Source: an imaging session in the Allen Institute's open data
# Interneurons that are busiest when there is little to see

Inhibition in cortex is usually expected to rise with the strength of a stimulus. In the upper layers of this mouse's primary visual cortex, most inhibitory neurons did the opposite. They were highly active in front of a plain grey screen or a faint pattern, and four in five became quieter as a drifting grating gained contrast. Only one in nine became more active.

The simple explanation is that the excited few inhibit the rest, and for contrast that fits. But fast gratings produced the deepest suppression of the session while engaging those few cells only weakly. The two kinds of suppression also ended differently: more than half of the deep one lifted within a second, while the milder one lingered. This patch of cortex seems to have more than one way of turning its interneurons down.

## The circuit and the experiment

Other work divides cortical interneurons into a few families. Parvalbumin (PV) cells inhibit the cell bodies of excitatory pyramidal neurons. Somatostatin (SST) cells inhibit their dendrites, and also inhibit most other interneurons. VIP cells mainly inhibit SST cells. Layer 1, just under the brain surface, has its own interneurons, many marked by the gene NDNF, which act on the dendritic tips where feedback from other areas arrives.

Here all these families carried the calcium indicator jGCaMP8s, so they were seen together but cannot be told apart. The Allen Institute imaged a male mouse, nearly five months old, in eight planes from 30 to 290 µm deep, each 400 µm across and sampled about 11 times a second. The planes held 581 interneurons, after removal of five likely duplicates.

The session belongs to a learning project, but it involved no task. The mouse stood on a disc, free to run, and watched 1,091 gratings drifting in eight directions. Each lasted two seconds and was followed by one second of grey. Two 14-minute blocks varied contrast from 5 to 80% at one cycle per second (1 Hz). Two others varied speed from 1 to 15 Hz at 80% contrast. Six minutes of grey divided the hour in half.

Activity is given as ΔF/F, the percentage by which fluorescence exceeds a cell's estimated baseline, and differences are given in percentage points. Zero means baseline, which need not be silence. Unless stated otherwise, numbers refer to the last second of a grating, with the mouse still.

## Contrast quiets four cells in five

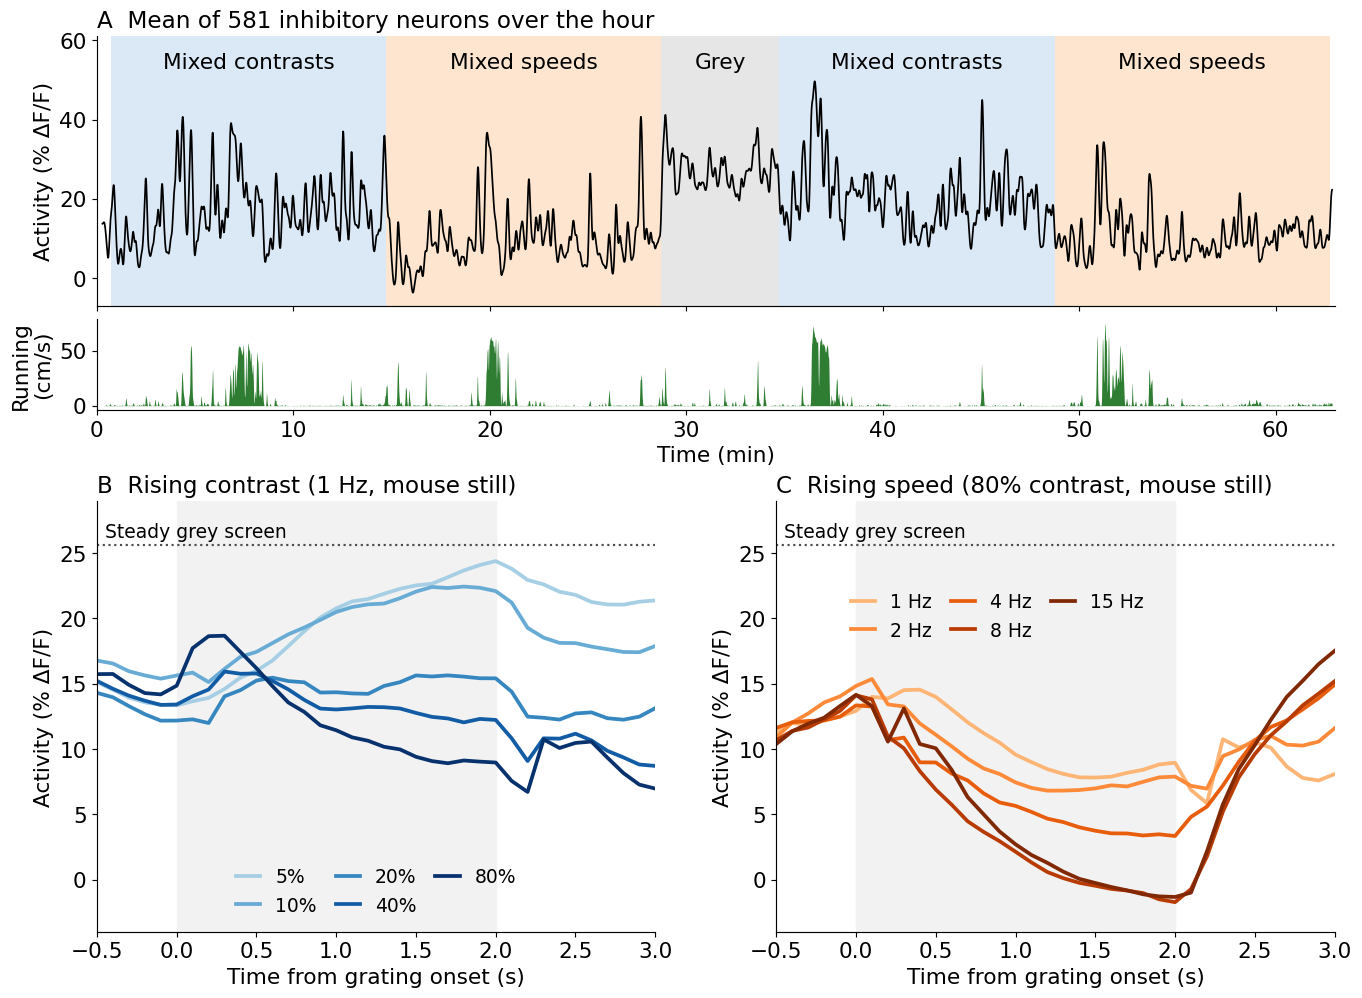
The population changed its level with the blocks (panel A). With the mouse at rest, it averaged 26% ΔF/F during the long grey period, 15 to 16% across the contrast blocks and 7 to 8% in the speed blocks. It climbed within seconds when the gratings stopped and stayed high for all six minutes. Of all conditions, steady grey gave the highest activity in 45% of cells, and the two faintest gratings in another 35%.

Single gratings had a graded effect (panel B). Mean activity was 23% at the faintest contrast, then 22, 15, 13 and 10% with each doubling. Between the faintest and strongest gratings, 461 cells (79%) fell significantly and 64 (11%) rose. I call these the suppressed and the driven cells. The strongest grating pushed 70% of cells below their steady grey level and 63% below their level just before it. Suppressed cells picked in one half of the session kept their sign in the other half at least 95% of the time, and driven cells at least 86% of the time. On grey the groups were far apart, with suppressed cells at 30% and driven cells at 4%.

The suppression took time. A strong grating in the contrast blocks first lifted the population by about four points, peaking near 0.3 seconds, and only then pulled it down. Faint gratings produced a slow climb toward the grey level. That climb was partly recovery from earlier gratings, but probably also a real response: at 5% contrast the cells gained nine points, against three on the 12 occasions in those blocks when the screen stayed blank and the mouse was still. Blanks in the speed blocks, however, brought a 13-point climb on their own.

Gratings can dim fluorescence by widening blood vessels (Yogesh et al., 2025, eLife), and light from the surrounding mesh of fibres, the neuropil, leaks into each cell's signal. Neither accounts well for this suppression. It appeared in 84% of cells with no neuropil correction and in 61% with a deliberately heavy one. Outside the driven group, it also scaled with the activity a cell had to lose, from 4 points in the fifth of cells quietest on grey to 24 points in the busiest fifth.

Part of this pattern is known. VIP cells favour low contrast and are suppressed by high contrast, while SST cells do the reverse (Millman et al., 2020, eLife). The driven cells therefore resemble SST cells, though they could include PV cells, and SST inhibition is a plausible cause of the fall. The surprise is its reach, since VIP cells make up only about a fifth of upper-layer interneurons. A survey of molecularly identified cells found most families mainly excited by gratings (Bugeon et al., 2022, Nature). Those gratings lasted half a second, however, and at that point the suppression by slow gratings here had barely begun.

## Fast gratings quiet both groups

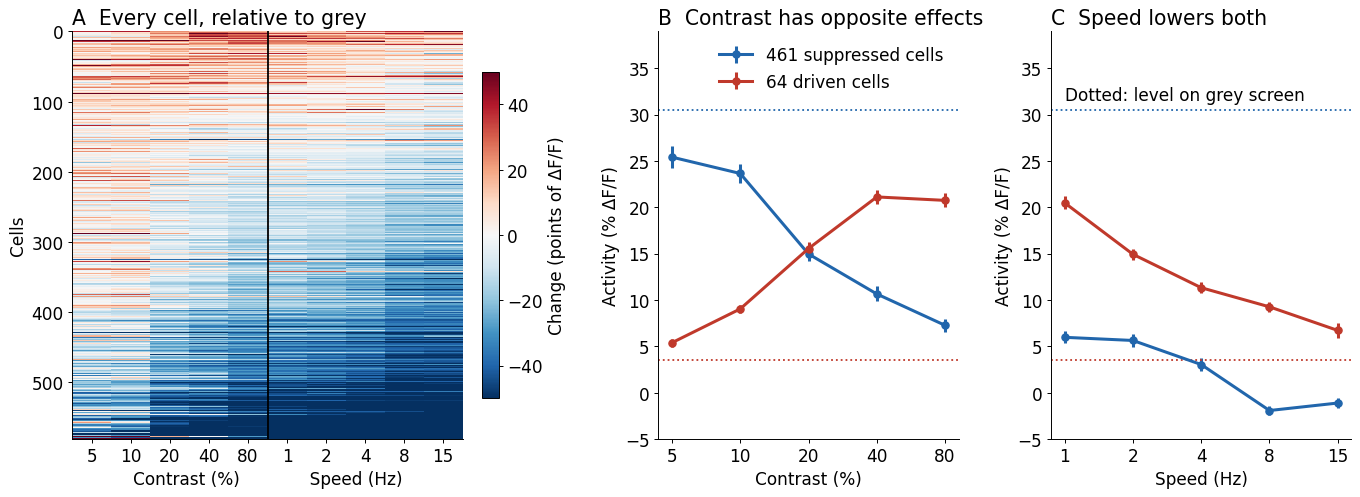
Suppression was spread along a continuum (panel A, with cells ordered by the first half of the session and shown in the second). As contrast rose, the two groups moved as mirror images and crossed near 20% (panel B). If the driven cells were the only source of suppression, any stimulus that drove them less should release the others.

Speed broke that rule (panel C). From 1 to 15 Hz, the driven cells fell from 20% to 7%, close to their grey level. The suppressed cells fell too, from 6% to about −1%. Both falls survived heavy neuropil correction, although the driven cells then kept about two-fifths of their response. Across the whole population, 72% of cells were significantly less active at 8–15 Hz than at 1 Hz, and only 5% were more active. Nor did the groups trade off across repeats of the same strong, slow grating: their fluctuations were essentially unrelated (correlation 0.07).

A fast grating was not simply too quick for the cortex to register. An invisible stimulus would have let the cells drift back to their high grey level, whereas 82% of them sat significantly below it.

My guess is that fast gratings withdraw excitation. Mouse visual cortex prefers lower temporal frequencies than its thalamic input does (Camillo et al., 2020, Frontiers in Neuroscience). Fast input might therefore recruit inhibition in the input layer, below the imaged planes, while exciting few pyramidal cells. The ongoing activity that sustains upper-layer interneurons would then collapse. Cortex is known to be coupled tightly enough for excitatory and inhibitory firing to fall together (Sanzeni et al., 2020, eLife).

A local source remains possible. Thirty-one cells did rise during fast gratings, all but one at 178 µm or deeper, although only 12 still did so without neuropil correction. About two-thirds of the 31 were driven cells, so part of that group kept responding at speed. A few such cells with wide axons could inhibit many neighbours.

## The deepest suppression is the first to lift

When a fast grating ended, the population rose by 15 points within 0.6 to 0.9 seconds, just over half the way back to its grey level. After a 1 Hz grating of the same contrast it dipped, gave a brief bump and made no net recovery, as the suppressed cells regained only three points and the driven cells switched off. The curves in panel C of the first figure therefore cross. Activity was lowest during the fastest gratings but highest after them, at 14.5% following 15 Hz against 8.5% following 1 Hz. This reversal was significant in 226 individual cells (39%).

The effect of contrast spilled into later trials. Compared with a faint grating, a strong one left the population 13 points lower just before the next grating, a difference that may include a lingering lift from the faint one. It was 4 points nearly four seconds after the grating had ended, and undetectable by seven seconds. The one-second gaps were thus never a true resting state. The difference between slow and fast gratings was no longer detectable at four seconds.

Slow gratings may leave a fading trace, such as depressed excitatory synapses or inhibition through GABA-B receptors, which fast gratings avoid if they drive the local circuit less. That is a guess, and the lingering dip is less secure than the suppression itself. It was fairly similar in quiet and busy cells, and heavy neuropil correction cut the share of cells that were higher after fast than slow gratings from 51% to 25%. Blood flow may contribute to it. The quick recovery from fast gratings survived that correction and was clear in the brightest cells.

A small set of 24 cells (4%) marked the end of a slow grating. They jumped from 6% to 18% within 0.3 seconds of its disappearance, overshooting their level before the grating. The burst needed high contrast. After fast gratings the rise was about two-thirds as large and did not overshoot, so it was not a rebound proportional to the depth of suppression. These cells were somewhat commoner in layer 1 (8%, against 3% below). They also gave a smaller burst when a strong grating appeared, so they may be answering a brief input triggered by abrupt change.

## Layer 1 gives way first, and deeper cells carry the detail

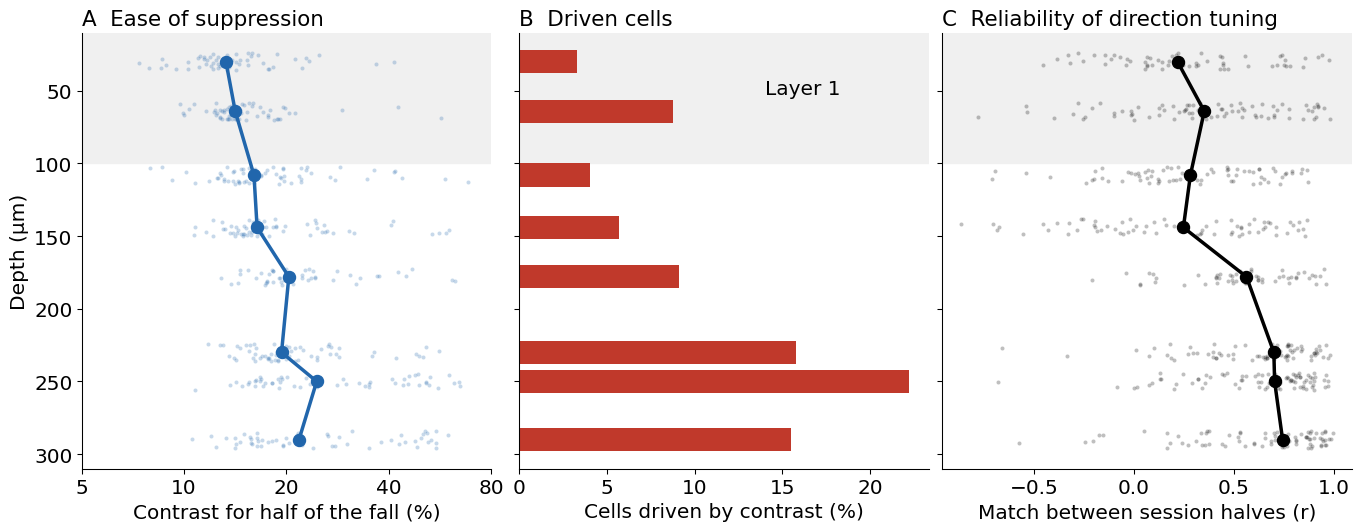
Suppressed cells were the majority at every depth, but the shallow ones yielded to weaker stimuli (panel A, where small dots are cells and large dots are medians). The typical suppressed cell in layer 1 had completed half of its fall by 14% contrast. The figure was 18% at 108–178 µm and 21% at 230–290 µm. This order held in both halves of the session, in the brightest cells alone, and with or without neuropil correction.

Driven cells were concentrated lower down (panel B). They made up 6% of cells above 200 µm and 18% below, though that difference shrank considerably without neuropil correction.

In auditory cortex, louder sounds recruit SST cells and suppress layer 1 NDNF cells, and blocking SST output abolishes the suppression (Abs et al., 2018, Neuron). The same wiring could be at work here, with deeper SST cells sending axons up to layer 1. If so, control of pyramidal dendrites would start passing from layer 1 cells to SST cells at quite low contrast.

Deeper cells also said more about the grating. Direction tuning, which mostly reflected the orientation of the bars, repeated between session halves with a median correlation of 0.31 in layer 1 and 0.71 below 200 µm (panel C). The main step lay between 144 and 178 µm. Equal-sized samples of cells identified which of the eight directions had been shown on 56% of held-out trials in layer 1 and 85% at depth, where chance is 12.5%.

Suppression did not erase this information. The suppressed cells together identified the direction on 89% of trials, although 84% of them stayed below their grey level even for their best direction. Cell for cell, the driven group was more informative, partly because it lay deeper: its 64 members scored 84%, against 47% for as many suppressed cells drawn at random and 64% for ones matched in depth. The full population scored 60% even at 5% contrast, so a mean close to the grey level concealed a specific pattern. Deeper interneurons probably inherit their tuning from nearby pyramidal cells, while shallow ones pool broader inputs.

## Running lifts one group and amplifies the other

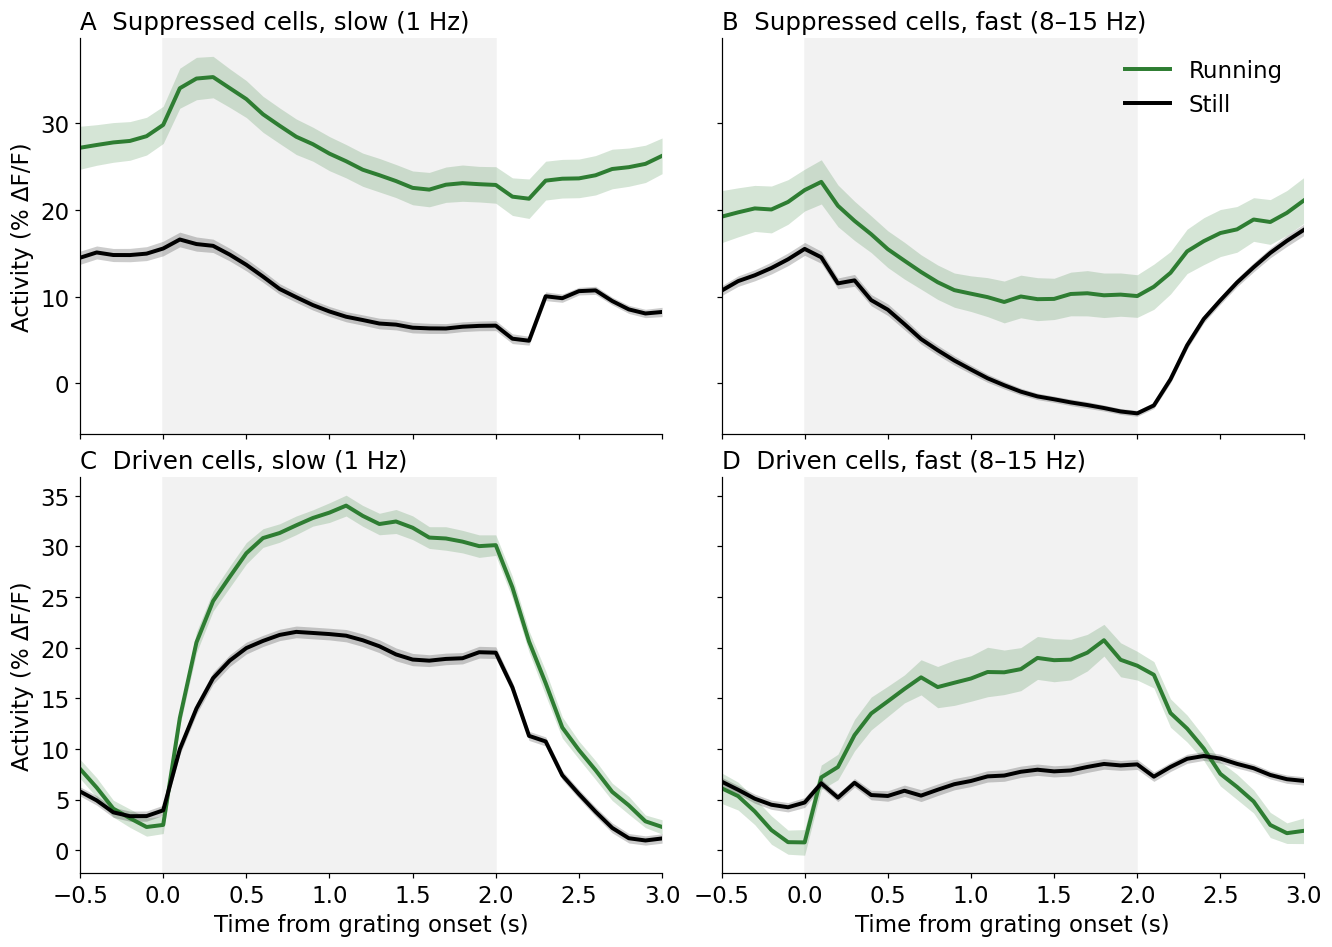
The mouse ran for 13% of the session, mostly in four long bouts, one in each block. In suppressed cells, running raised activity before the grating arrived (panels A and B, with bands showing standard errors across trials). Ahead of strong, slow gratings they sat at 28% instead of 15%. About two-thirds of them rose with running, while one in six fell. Vision still pushed the group down from there. During running they averaged 48% for faint gratings, 24% for strong slow ones and 10% for fast ones. The suppression is therefore not just a feature of a resting or drowsy animal.

In driven cells, running left the average level between gratings at about 4%, because it raised and lowered similar numbers of them, and it enlarged the visual response (panels C and D). Their rise to a strong, slow grating grew from 16 to 28 points. Their rise to fast gratings grew from 3 to about 15 points, so running brought out a response that was weak at rest. Both gains appeared in every block that tested them, and with or without neuropil correction. They rest, however, on only 32 slow and 17 fast trials of sustained running.

Running is known to excite VIP cells and also to increase the responses of SST cells to large stimuli (Dipoppa et al., 2018, Neuron). The two group averages fit that pattern. A steady arousal input, perhaps acetylcholine, probably lifts the suppressed cells, while the driven cells pass on a larger visual response from pyramidal neurons. A simple seesaw does not fit, because both groups were more active during gratings when the mouse ran.

## The contrast effect started weak, then held

For the first seven minutes of gratings, the suppressed cells were only weakly sensitive to contrast. Their fall across the contrast range was 5 ± 2 points (estimate and standard error), or 10 when trials with movement were included. In the next seven minutes it was 21 points, and in the two halves of the later contrast block it was 25 and 22. The driven cells rose by 16, 15, 18 and 15 points over the same four periods, so the stimulus was reaching the cortex equally well throughout.

The suppressed cells were not dim at the start. Their fluorescence was high on the opening grey screen and faded over the first minutes, which inflates the early baseline and makes activity look low there in the first figure. Against a fixed baseline, their activity during faint gratings barely changed between the first two periods (25% to 28%), while that during strong gratings fell from 20% to 7%. Some of the fading may be bleaching, so it is unclear whether strong gratings came to suppress more or faint ones to excite more.

The effect reached full size around the mouse's first long run, although a gradual build-up fits almost as well as a step. A lasting shift in arousal is a plausible cause, but this was a single event noticed after the fact.

Afterwards the suppression showed no fatigue. Fast gratings lowered the suppressed cells by 14.6 points in the first speed block and by 14.3 in the second, half an hour later.

## What this session does and does not establish

In this mouse, most upper-layer interneurons carried a high ongoing activity that running usually raised and strong visual input removed. A smaller, deeper group was quiet on grey and reported slow, high-contrast patterns. Fewer active interneurons need not mean less inhibition of pyramidal cells, because many of the quieted cells may themselves inhibit other interneurons. No pyramidal cells were recorded, and every assignment to a family above is an inference.

The 79% figure describes the cells that could be seen. Cells with high ongoing activity are bright and easy to find, so quiet driven cells may be undercounted. Pupil size, eye movements and shifts of focus during running were unavailable. The focus drifted by 7 to 9 µm over the hour, although slow drift cannot produce differences between interleaved gratings. The logged grating times ran 20 seconds early and were shifted to match, and the contrast and speed of each trial were reconstructed from numbered conditions and checked against the responses.

The clearest open question is what silences the interneurons during fast motion. If SST cells account for the contrast effect and lost excitation accounts for the speed effect, blocking SST output should relieve the first and leave much of the second intact.

